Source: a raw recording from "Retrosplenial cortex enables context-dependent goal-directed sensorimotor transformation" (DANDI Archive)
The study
Thirsty head-fixed mice learn to lick for water within 1 s of a 3 ms deflection of one whisker, but only during one of two background noises, which alternate every 20 trials; licking after a 10 ms tone is always rewarded. The authors ask how context changes cortical activity between sensation and movement.

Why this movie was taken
It is one of many recordings, not chosen for its content. Awake mouse PB185 (female, C57BL/6; line inferred), widefield jRGECO1a fluorescence of the left dorsal cortex through the cleared skull; brighter means more population calcium, but blood volume also alters brightness. Single cells are not resolved. One dF/F panel, black -2.3% to white +9.1%, each pixel's 25th percentile subtracted; no haemodynamic, motion or bleaching correction. Anterior right, lateral up, midline at bottom; top right corner is outside the brain. Pixels 27.8 µm before 2x enlargement; 200 frames, each averaging 15 raw frames (0.15 s), 0-29.85 s. Brown noise (whisker rewarded). Whisker 2.9 and 19.1 s (first licks ~3.5, ~19.6 s); tone 10.5 and 29.3 s (~10.9, ~29.8 s); all watered. Other movements unlisted. Approximate atlas positions (x, y %): whisker S1 (36,42), S2 (34,26), auditory (26,18), tongue/jaw S1 (61,41), M1 (74,52), anterolateral motor (80,66), whisker M1/M2 (70,81), retrosplenial (43,90).

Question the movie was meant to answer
Does brightness change around whisker, tone and licking events, where and when, and do the trial types differ?

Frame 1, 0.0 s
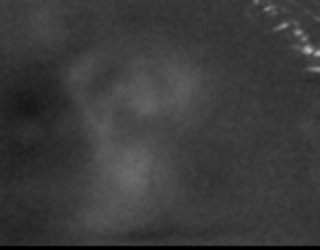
The dorsal cortex of this awake mouse is a set of linked maps. Whisker deflection normally reaches barrel cortex (whisker S1) through brainstem and thalamus, then S2 and whisker motor cortex through corticocortical connections. Tones enter auditory cortex laterally, while anterolateral motor and tongue/jaw areas help plan and execute licking. jRGECO1a brightens when calcium enters active neurons, so each area's signal pools spiking and synaptic activity from many cells, with blood volume mixed in. The experiment probes how a brief touch, rewarded here because brown noise is playing, becomes a lick, and how that differs from the always-rewarded tone.

The first whisker stimulus is still 2.9 s away, so the cortex shows ongoing rather than evoked activity. Modest patches of raised signal, roughly 2% above baseline, lie over somatosensory cortex between the whisker and tongue/jaw areas and in medial parietal or trunk/limb cortex, with a fainter band behind whisker S1. Frontal motor areas sit near baseline, and posterior, probably visual, cortex falls below it. This uneven pattern could reflect small whisker or body movements, spontaneous fluctuations or a slow vascular change; one frame cannot separate them. The quiet frontal cortex gives no sign of a widespread licking-type response.

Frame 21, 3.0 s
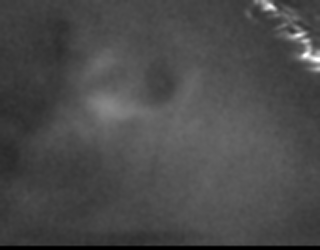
Whisker S1 and S2 are now probably responding to the deflection at 2.9 s. Within about 0.1-0.25 s, a compact focus appears in whisker S1, roughly 3.5% above baseline and about 2% above surrounding cortex, with a weaker one lateral to it in S2. This fits thalamic input exciting the barrel cortex, with S2 driven by S1, by thalamus or by both; frames of 0.15 s cannot order them. Similar red-indicator imaging found this paired response in calcium-reporting mice but not in tdTomato controls (PMC8285666).

Ongoing activity blurs the start. An arc from anterior whisker S1 to tongue/jaw S1 had already begun to rise by 2.7 s and reached about 2.5% at 2.85 s, so some whisking or jaw movement may have preceded the touch; it eases as the whisker focus sharpens. M1 was also raised from 2.5 s, and the brain's edge shifts now, so body movement rivals touch or movement preparation there.

Earlier, tongue/jaw S1 fell to the display floor at 1.8 s, just as posterior, probably visual, cortex peaked near 3%; visual cortex then dropped below baseline by 2.5 s. Spontaneous swings are thus nearly as large as the response; its timing and paired locations make the touch interpretation stronger.

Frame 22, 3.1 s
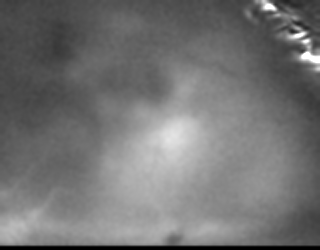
Within one 0.15 s step, the response shifts from a local whisker focus to broad sensorimotor recruitment. The strongest rise, from about 1-2% to nearly 8%, centres between whisker S1 and M1, medial to the tongue/jaw area, probably in limb somatosensory cortex. It extends toward trunk and medial parietal cortex, while M1, anterolateral and whisker motor areas reach roughly 4%. Whisker S1 and S2 lose their distinct foci, as expected if the touch volley was brief, and auditory cortex changes much less.

This jump is too fast to be mainly blood volume: limb cortex in a calcium-insensitive tdTomato mouse from the same study never changed by more than about 1% per step, so rising calcium in many neurons is the likelier source. The midline strip and posterior corner also jump to about 5%, but these brighten just as strongly in that tdTomato mouse, so sinus blood or tissue motion can explain them without retrosplenial firing.

The recruitment precedes the first lick by about 0.2-0.3 s, but a limb-centred peak rather than a tongue/jaw one suggests a touch-triggered body or forelimb movement, with its sensory feedback, alongside any lick preparation. Arousal could add the widespread component. Movements are unlisted, so these cannot be separated here.

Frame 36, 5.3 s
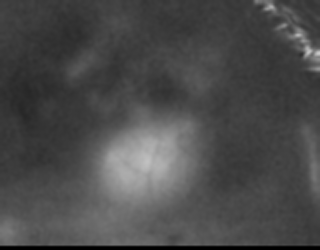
The cortex moves from broad recruitment to a lasting response confined mainly to limb, and perhaps trunk, somatosensory cortex. Just before the first lick, at 3.3 s, the anterolateral limb focus, probably forelimb, strengthens and a second appears posteromedially, probably hindlimb, while frontal motor and tongue/jaw areas stay raised. The forelimb focus drops by 3.9 s as the hindlimb one persists; both then flare near the display limit at 4.2 s. This separate waxing supports the earlier limb reading and suggests successive movements or posture changes during licking and drinking.

From 4.5 s, the foci merge into one sharply bounded patch that does not decay steadily: it holds at about 6-8%, with surges at 4.65 and 5.1 s, and only then drops to about 5% in a single step. Repeated limb input, more than slow indicator decay, probably sustains it. M1 and anterolateral motor cortex fall to near baseline by 5.3 s, and tongue/jaw cortex keeps a weak signal until 5.1 s.

A narrow band between auditory cortex and S2 brightens with the limb plateau, though no tone has sounded; it may be a movement signal, or part of S2. Vessel-like dark lines cross the limb patch, so dilation or slight tissue movement may also affect brightness.

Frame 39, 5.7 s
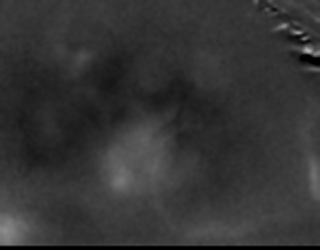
The sustained limb response now collapses, probably because movement-related input to limb somatosensory cortex has fallen sharply. The patch drops from about 5% to 2% in 0.45 s, as calcium and indicator signals would decay once firing falls. This quick decline suggests that continuing activity, more than slow indicator decay, maintained the earlier plateau. The brain's edge shifts at 5.1-5.25 s, as the fall begins, so the animal probably changed posture then; the size of the fall still exceeds what motion or blood produces over lateral cortex in a calcium-insensitive mouse.

The shutdown is uneven. By 5.7 s a small focus of about 3% stands out in probable hindlimb or trunk cortex, consistent with a small posture adjustment. The narrow band beside auditory cortex, present through the plateau, shrinks to a faint focus, so it ends with the limb response rather than arising separately.

The posterior midline corner dips and recovers to about 3-4%, but it flickers like this in tdTomato recordings too, so sinus blood or tissue motion is at least as likely as retrosplenial or visual activity. Cortex around whisker S1 falls below baseline, through reduced activity or greater blood absorption.

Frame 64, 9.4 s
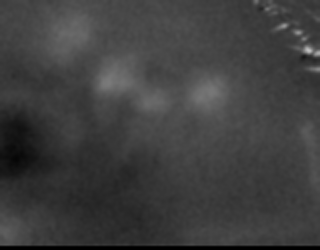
With no stimulus, the cortex moves from the aftermath of the trial into spontaneous activity. The limb patch is gone by 5.9-6.3 s. A sharply bounded area spanning whisker S1 and tongue/jaw cortex then falls to the display floor within one 0.15 s step at 6.45 s and recovers from about 6.9 s. So abrupt a fall fits a local pause in firing after licking better than a slow blood-volume change, which may deepen it.

A branching surface vessel running to the midline, probably a vein draining limb cortex into the sagittal sinus, brightens from about 5.9 s, peaks at 6.5-7.4 s together with the midline band, then fades by 8.4 s. Oxygen-rich blood washing through after the limb response could cause this; a change in calibre is an alternative. The same kind of veins brighten in calcium-insensitive tdTomato recordings, so this is not neuronal calcium.

Local activity then shifts rapidly. Limb cortex rises weakly at 7.05 and 8.4 s, and visual cortex brightens at 7.5 s and is dark by 8.2 s. Paired foci in whisker S1 reach about 4% at 7.8 s without any deflection, at least as bright as the response at 3.0 s; whisking is a likely cause. By 9.4 s foci near 2-3% occupy the S2/whisker S1 border, anterior whisker S1 and tongue/jaw S1, suggesting orofacial movement.

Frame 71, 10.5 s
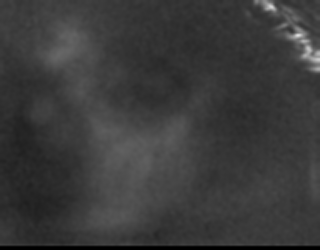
The tone at 10.5 s reaches a cortex already busy with its own activity. From 9.4 s, the orofacial foci merge between anterior whisker S1 and tongue/jaw S1, then fade by 10.2 s. Posterior, probably visual, cortex recovers from its trough between 9.6 and 9.8 s, and a neighbouring patch behind whisker S1 peaks near 10 s. This shifting sequence fits spontaneous or movement-linked activity.

Near the tone, auditory cortex and its posterior border sharpen to about 2%, from a fainter signal at 10.4 s, which fits the start of a sound response. The same region was equally bright at 9.6 s, so one frame is weak evidence.

At the same time, limb/trunk somatosensory and medial parietal cortex brighten while visual cortex dims. A weak medial precursor appears at 10.4 s, and the brain's edge shifts at 10.5 s, so body movement is a strong rival to a tone effect. Anterolateral motor cortex stays near baseline, and whisker S1 lacks the focus seen after the whisker stimulus.

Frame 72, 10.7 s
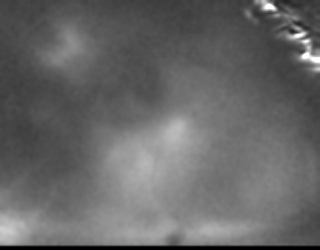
The tone response now appears to spread into broad sensorimotor recruitment before the first lick at about 10.9 s. Auditory cortex and its posterior border roughly double to about 4%, exceeding the 9.6 s fluctuation and strengthening the sound-response reading, although part of the gain belongs to a cortex-wide rise.

Limb somatosensory cortex climbs from about 2% to nearly 6%, with separate probable forelimb and hindlimb foci like those after the whisker stimulus. M1, anterolateral and tongue/jaw cortex rise from near baseline to about 2.5-3%. Lick preparation could contribute, but the limb peaks again favour body movement and its sensory feedback: in other mice, tones alone trigger whisking with whole-body twitches (PMC13326863). The posterior corner and midline strip rise to about 5-6%, but sinus blood or motion brightens both in calcium-insensitive mice, so neither can be read as retrosplenial or medial frontal activity.

Whisker S1 stays comparatively weak. The two trials thus differ at their sensory entry areas but share limb and frontal recruitment, which began before licking in both.

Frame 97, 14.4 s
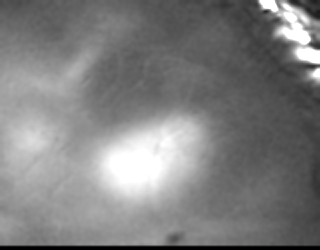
After the first lick at about 10.9 s, cortical activity passes from a lick-related network to limb areas. The auditory focus is gone by 11.3 s, as expected for a brief tone response, while tongue/jaw, M1 and anterolateral motor cortex ease from about 4-4.5% to 2.5-3% by 11.8 s, consistent with licking, and decline further by 12.6 s. The strong midline strip also fades; sinus blood or motion can produce it without firing.

Limb somatosensory cortex then builds a sharply bounded patch, starting with a probable hindlimb focus at 11.8 s. Its hindlimb part reaches the display limit at 12.9 s, falls to about 5.5% by 13.8 s and passes the limit again at 14.4 s. This waxing, far from the tone and with frontal cortex low, favours limb or posture movements over a reward-locked response. The brain's edge shifts strongly at 13.2 and 13.8 s, which supports movement but also distorts brightness.

A broad posterior wave accompanies the first burst. Visual cortex, in troughs at 11.3 and 11.7 s, jumps to about 5% at 12.9 s; auditory cortex and whisker S1 follow, reaching 4-5% by 13.5 s, with frontal cortex near 1%. Arousal or vigorous movement could drive this. Whisker S1 is thus brighter, though more diffusely, than after the first deflection, so neither its brightness nor auditory cortex's identifies a stimulus.

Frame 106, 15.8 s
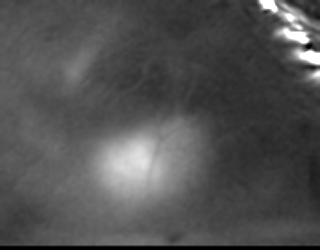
Limb somatosensory cortex fires another movement-like burst, then its activity narrows toward the probable hindlimb zone. The patch eases from the 14.4 s peak to about 6-8% by 14.8 s and returns to near the display limit at 15.3 s. The forelimb side then falls to about 4% by 15.8 s while the hindlimb side holds near 7%. This uneven decay supports partly separate inputs to the two zones, perhaps from stepping or a posture change.

The visual focus is fading by 15.0 s, just as auditory cortex rises abruptly with no tone, to about 6.5% at 15.0 s and nearly 8% at 15.15 s, twice its response at 10.7 s; it is back to a narrow band by 15.6 s. Self-generated sound, movement or spontaneous activity could drive it; in other mice auditory neurons do fire with spontaneous whisking and body twitches (PMC13326863). Amplitude here therefore does not identify a tone.

By 15.8 s most other cortex has dropped roughly 2%, with frontal areas near baseline, through falling arousal or greater blood absorption. Vessel lines in the patch turn from bright to dark, suggesting slight tissue motion or calibre change.

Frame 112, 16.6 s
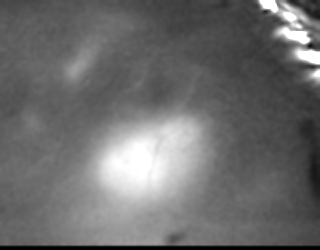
Limb somatosensory cortex is driven again in repeated bursts. The probable hindlimb zone surges at 15.9 s, eases over the next two frames, and surges more widely past the display limit at 16.4 s; by 16.6 s it is still near that limit. The forelimb side rises and falls in step at a lower level, to about 6% at 15.9 and 16.4 s and then 7.5% at 16.6 s. The two zones therefore share most of their drive here, probably from successive whole-limb or body movements such as bracing; the persistent hindlimb bias, rather than any staggered order, is what suggests partly separate inputs. The steep rises favour calcium over blood volume. The brain's edge shifts only modestly, far less than at 13-14 s, so motion is a weaker rival than before.

Much of the surrounding cortex rises and falls weakly with the surges, perhaps through arousal, but frontal motor areas stay near 1%, giving no licking-type pattern. The band beside auditory cortex strengthens modestly to about 4% without a tone, and a small posterior, probably visual, focus appears briefly near 16 s.

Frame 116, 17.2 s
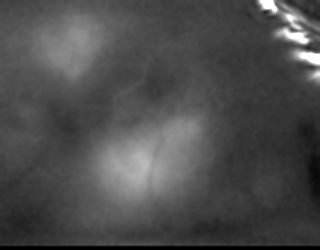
The movement-like drive to limb somatosensory cortex weakens and then drops sharply. The probable hindlimb zone eases from the display limit to roughly 7% by 16.8 s and stays there until 17.1 s, while the forelimb zone holds near 7%. Both then fall together to about 5% and 4% in the last 0.15 s step. The plateau suggests limb input was still sustaining firing, and the drop suggests that it weakened for both zones, though one step cannot show that it ended. Much of the cortex dims by 1-1.5% at the same step, so a global fall in arousal or a blood-volume change accounts for part of the drop.

Auditory cortex does the opposite beforehand: the narrow band at its border broadens laterally into a patch of about 5% by 17.1 s, with no tone. Its growth while limb activity only holds or wanes argues against a simple spillover of the limb bursts; self-generated sound, movement or spontaneous activity is possible.

Retrosplenial and medial posterior cortex fall 2-3% by 16.8 s, before the limb collapse, so separate processes probably control them. Frontal motor areas stay low, showing no lick preparation.

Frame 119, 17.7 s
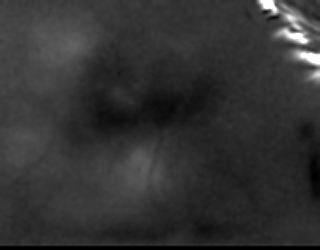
Limb somatosensory cortex now shuts down one zone at a time, forelimb before hindlimb. The probable forelimb zone falls from about 4% to 2% by 17.4 s and reaches baseline by 17.7 s. The hindlimb zone holds near 5% at 17.4 s, then drops to about 1.5% within 0.3 s. Hindlimb drive therefore probably outlasted forelimb drive by about 0.15-0.3 s. Steady vessels and brain edge make motion an unlikely cause.

From whisker S1 to tongue/jaw S1, a band sinks to nearly -2%, resembling the trough after the first trial. Its return without a recent reward makes a purely post-licking explanation less likely. Whisker or orofacial movement may have stopped, or falling calcium may unmask blood-volume absorption left by the bursts.

The auditory patch fades from about 4% to 1%, so its separate rise nevertheless ends in a shared quietening. Frontal areas stay near baseline.

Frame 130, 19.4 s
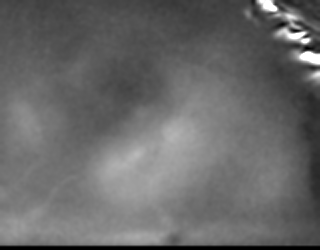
The limb response ends, and spontaneous orofacial activity gives way to broad sensorimotor recruitment after the whisker deflection at 19.1 s. Limb cortex is near or below baseline at 18.0 s, and its draining vein then brightens from about 18.2 to 19.1 s, repeating the delayed vascular signal seen after the first trial. Posterior, probably visual, cortex swings from a trough at 18.3-18.6 s to a rise by 19.1 s.

Small foci between whisker and tongue/jaw S1 appear at 18.6-18.8 s, before the stimulus, suggesting whisking or jaw movement. At 19.1 s the strongest focus, about 4%, lies in tongue/jaw S1, while whisker S1 stays dim. At 19.2 s limb cortex and frontal motor areas have begun to rise, by about 1.5-2.5%, and whisker S1 rises only with the cortex around it, forming no focus. By 19.4 s the limb zones reach about 5%, and frontal motor areas about 3%, before the first lick at about 19.6 s.

This repeats the broad pattern of 3.1 s without its local S1 stage. A volley shorter than 0.15 s, or one hidden by whisking already under way, could be diluted, but no gap in the record explains its absence. The brain's edge shifts too, so body movement again rivals lick preparation.

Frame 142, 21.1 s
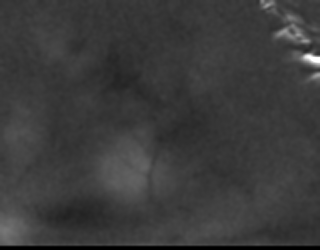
Cortical activity moves from the lick-related network into limb somatosensory cortex, then shuts down zone by zone. Around the first lick (about 19.6 s), tongue/jaw and frontal motor cortex form a raised arc of about 3-4% while whisker S1 stays low. Both limb zones then surge, the forelimb side exceeding 8% at 20.0 s, and fall together to about 3.5% by 20.4-20.6 s as the arc fades. The probable hindlimb zone alone rebounds to about 6% at 20.7-20.9 s, then drops to 2% by 21.1 s, suggesting a separate leg or posture movement.

The first whisker trial also flared around licking, but its limb plateau lasted past 5 s. This shorter, two-burst response fits variable movement better than a fixed reward response.

The posterior midline corner peaks near 6% with the first surge and not with the second. Because the midline and this corner brighten in calcium-insensitive mice as well, blood or motion during licking explains it as readily as arousal-driven firing. A branching vessel stays dark even as the patch fades, so dilation may add absorption, although slight motion could mimic it.

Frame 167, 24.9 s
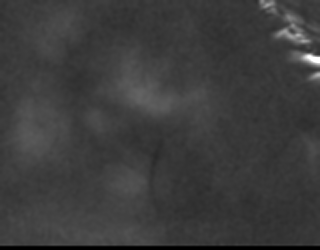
With no stimulus between trials, the cortex passes from the limb response through a vascular aftermath into spontaneous activity. The hindlimb patch is gone by 21.8 s, and the vein draining limb cortex turns from dark to bright with the midline band, most clearly from 22.0 to 22.8 s, before darkening by 23.7 s. This third repeat strengthens the idea of a delayed blood signal following limb activity.

Posterior, probably visual, cortex swings from a weak trough at 21.8 s to a broad rise of about 2-3% by 22.4 s, then narrows to a patch. A patch of about 3% also crosses posterior whisker S1 and S2 at 22.1 s, again without a deflection. A dark zone beside it, toward tongue/jaw S1, comes and goes until 23.1 s, interrupted by a focus at 22.5 s; by 23.4 s paired compact foci replace it and become a shifting arc. Renewed whisking or jaw movement is a likely source, since the brain's edge stays steady.

Auditory cortex peaks near 3% at 24.3 s without a tone, then fades as a weak hindlimb focus returns. Frontal motor areas stay near baseline, giving no sign of lick preparation.

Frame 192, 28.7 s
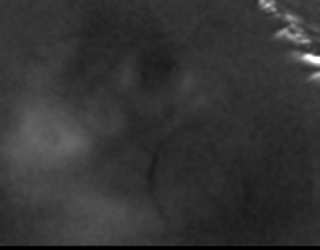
Between trials, spontaneous activity alternates between two systems: small orofacial domains and a broad posterior network. Whisker-related S1 and its border with tongue/jaw cortex first show shifting paired foci, then a ring of small ones at 26.1 s, consistent with renewed whisking or jaw movement. By 26.7-27.0 s these merge into a wider rise that also takes in auditory, retrosplenial and medial parietal cortex.

Probable visual, retrosplenial and medial parietal cortex then drop within one 0.15 s step at 27.45 s, while a focus bordering whisker S1 persists. The silence deepens and spreads: by 27.75 s a sharply bounded territory covering visual, auditory and posterior whisker cortex, about a quarter of the view, lies at the display floor. It clears in the next step at 27.9 s, leaving a smaller dark visual patch at 28.05 s. Such abrupt edges in time and space fit a coordinated pause in firing, as in quiet wakefulness, better than blood absorption, and the brain's edge is steady.

A separate trough crosses whisker-tongue/jaw cortex at 28.2-28.4 s while a focus near 2% sits in auditory cortex. Visual and retrosplenial cortex then rebound to about 2% and 0.5% by 28.7 s. Limb and frontal areas stay low, so no lick preparation is evident before the 29.3 s tone.

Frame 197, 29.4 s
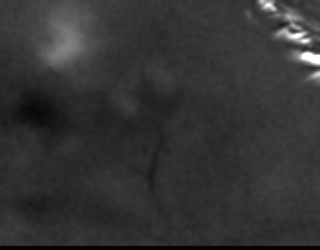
The tone at 29.3 s now drives a clear, local response in auditory cortex. A faint focus first shows in the 29.25-29.4 s frame, which includes the tone itself, and within the next 0.15 s step it climbs to about 3.5%. No focus sits at that spot at 29.1 s. This is cleaner than the first tone response because limb cortex shows no focus yet, which supports sound as the source, although this area has also brightened without tones. Most cortex rises about 1% at the same step, leaving frontal motor areas only near baseline about 0.4 s before the first lick; the brain's edge shifts too, so early movement could contribute.

Before the tone, posterior, probably visual, cortex drops from a raised level to the display floor in one step at 28.9 s, then partly recovers. Such an abrupt, bounded fall resembles the silence at 27.5-27.8 s and is fast for blood, so a pause in firing is plausible. Retrosplenial and medial posterior cortex decline more gradually until 29.3 s. Paired foci in and beside anterior whisker S1 peak at 29.3 s, probably reflecting spontaneous whisking.

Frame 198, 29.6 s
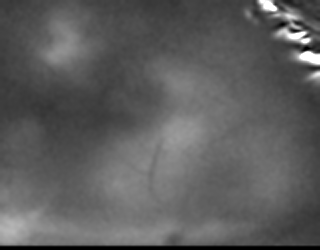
The tone response now passes from a local auditory signal into broad sensorimotor recruitment, about 0.25 s before the first lick near 29.8 s. Auditory cortex gains only about 0.5%, reaching roughly 4%, whereas probable forelimb cortex climbs from near baseline to about 4% and hindlimb cortex to about 3.5% in this 0.15 s step. Tongue/jaw cortex and M1, anterolateral and whisker motor areas rise to about 2-3%. The posterior midline corner reaches about 5%, but blood or motion could account for that.

This speed favours calcium over blood volume in limb cortex. The auditory lead over limb and frontal areas is clearer than in the first tone trial and fits sound triggering movement, lick preparation and perhaps arousal. The brain's edge shifts about as much as in the earlier trials, so body movement again starts with the recruitment.

Whisker S1 stays weak, near 1%. All four trials thus share pre-lick limb and frontal recruitment; the trial types differ mainly at sensory entry, although the second whisker trial showed no S1 focus in any frame around its stimulus.

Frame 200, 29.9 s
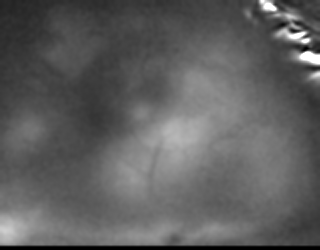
The tone response passes from auditory cortex to the movement network as the first lick begins (about 29.8 s). Auditory cortex falls from about 4% to 2.5% and then 1.5%, as expected when a 10 ms sound no longer drives firing. Probable forelimb cortex meanwhile climbs to nearly 6% and hindlimb cortex to about 4.5%. Tongue/jaw cortex and the area just anterior reach about 4%, and frontal motor cortex about 3%, consistent with lick execution and orofacial feedback. The opposite directions argue against global arousal, blood or motion as the sole cause, although the brain's edge is still shifting a little.

Most of whisker S1 stays near baseline, although a small focus emerges at its anteromedial border, perhaps from facial movement. A visual focus strengthens slightly, while the posterior midline corner stays bright.

The recording ends here, so this trial's later limb and vascular phases are unseen. All four rewarded trials share the movement-like recruitment; sensory entry looked distinct in the two tone trials and the first whisker trial only, so these few trials cannot establish a reliable difference.

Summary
The dorsal cortex links sensory maps to areas controlling movement, and jRGECO1a reports their pooled calcium with blood signals mixed in. After the 2.9 s whisker deflection, whisker S1 and S2 brightened briefly (3.0 s). By 3.1 s, limb somatosensory and frontal motor cortex had joined, before the first lick. The tones at 10.5 and 29.3 s instead raised auditory cortex, followed by similar recruitment; the second whisker trial (19.1 s) reached the same network with no S1 focus. Tongue/jaw and frontal signals around licking fit lick execution. In the three trials followed further, limb cortex flared around and after licking, probably from body movement. Its strongest bursts (12.9-16.6 s) came long after the tone, with frontal cortex low and, at 12.9-13.6 s, a broad posterior wave; they ended zone by zone by 17.7 s. Between trials, orofacial, whisker, auditory and posterior areas fluctuated spontaneously, with abrupt local silences (6.5-6.8, 27.5-27.8, 28.9 s). At 29.9 s, limb, tongue/jaw and frontal cortex were active together as licking began.

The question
Partly. Brightness changes around all four stimuli. Whisker S1/S2 lead at 3.0 s and auditory cortex at 29.4 s (less cleanly at 10.5-10.7 s); limb and frontal areas rise before licking at 3.1, 10.7, 19.2-19.4 and 29.6 s. Trial types appear to differ at sensory entry and then converge. The difference is not established: there are two trials per type, no S1 focus in the second whisker trial, whisker S1 as bright or brighter without a deflection (7.8, 13.5 s), and auditory rises without tones, up to nearly 8% at 15.15 s. The shared phase is confounded by movement: another mouse's licked trials show the same limb jump, and one mouse's unlicked whisker trials lack it in the first 0.3 s. Midline and posterior-corner brightening also occurs in a calcium-insensitive mouse, so it is not evidence of firing. Every trial was rewarded under one noise, so context cannot be tested.

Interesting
1. Probable forelimb and hindlimb zones wax and wane partly separately: forelimb shuts down first at 17.4-17.7 s and hindlimb alone rebounds at 20.7-20.9 s, although they surge together at 15.9-16.6 s. Successive posture changes or steps could drive them. I am fairly confident of the partial separation, less of the cause. Paw video, limb-map localisation and paw stimulation would test it.

2. A vein draining limb cortex brightens about 0.7-1 s after limb activity falls (peaks near 6.5-7.4, 18.5 and 22.1 s), though it also brightens during the bursts at 14.4-15.2 s. Similar veins brighten in a tdTomato mouse, so this is not calcium. Oxygenated blood washing through could explain it, with moderate confidence; vessel calibre or motion could contribute. Calcium-independent reflectance imaging and vessel-diameter measurements would separate these.

3. Probable visual, retrosplenial and medial parietal cortex dim together at 27.45 s; by 27.75 s the silence spreads over auditory and posterior whisker cortex, then clears within 0.15 s. This could be a coordinated pause in firing during quiet wakefulness. Its speed and sharp borders argue against blood, but one event gives only moderate to low confidence. Simultaneous electrophysiology, pupil tracking and haemodynamic correction would test it.

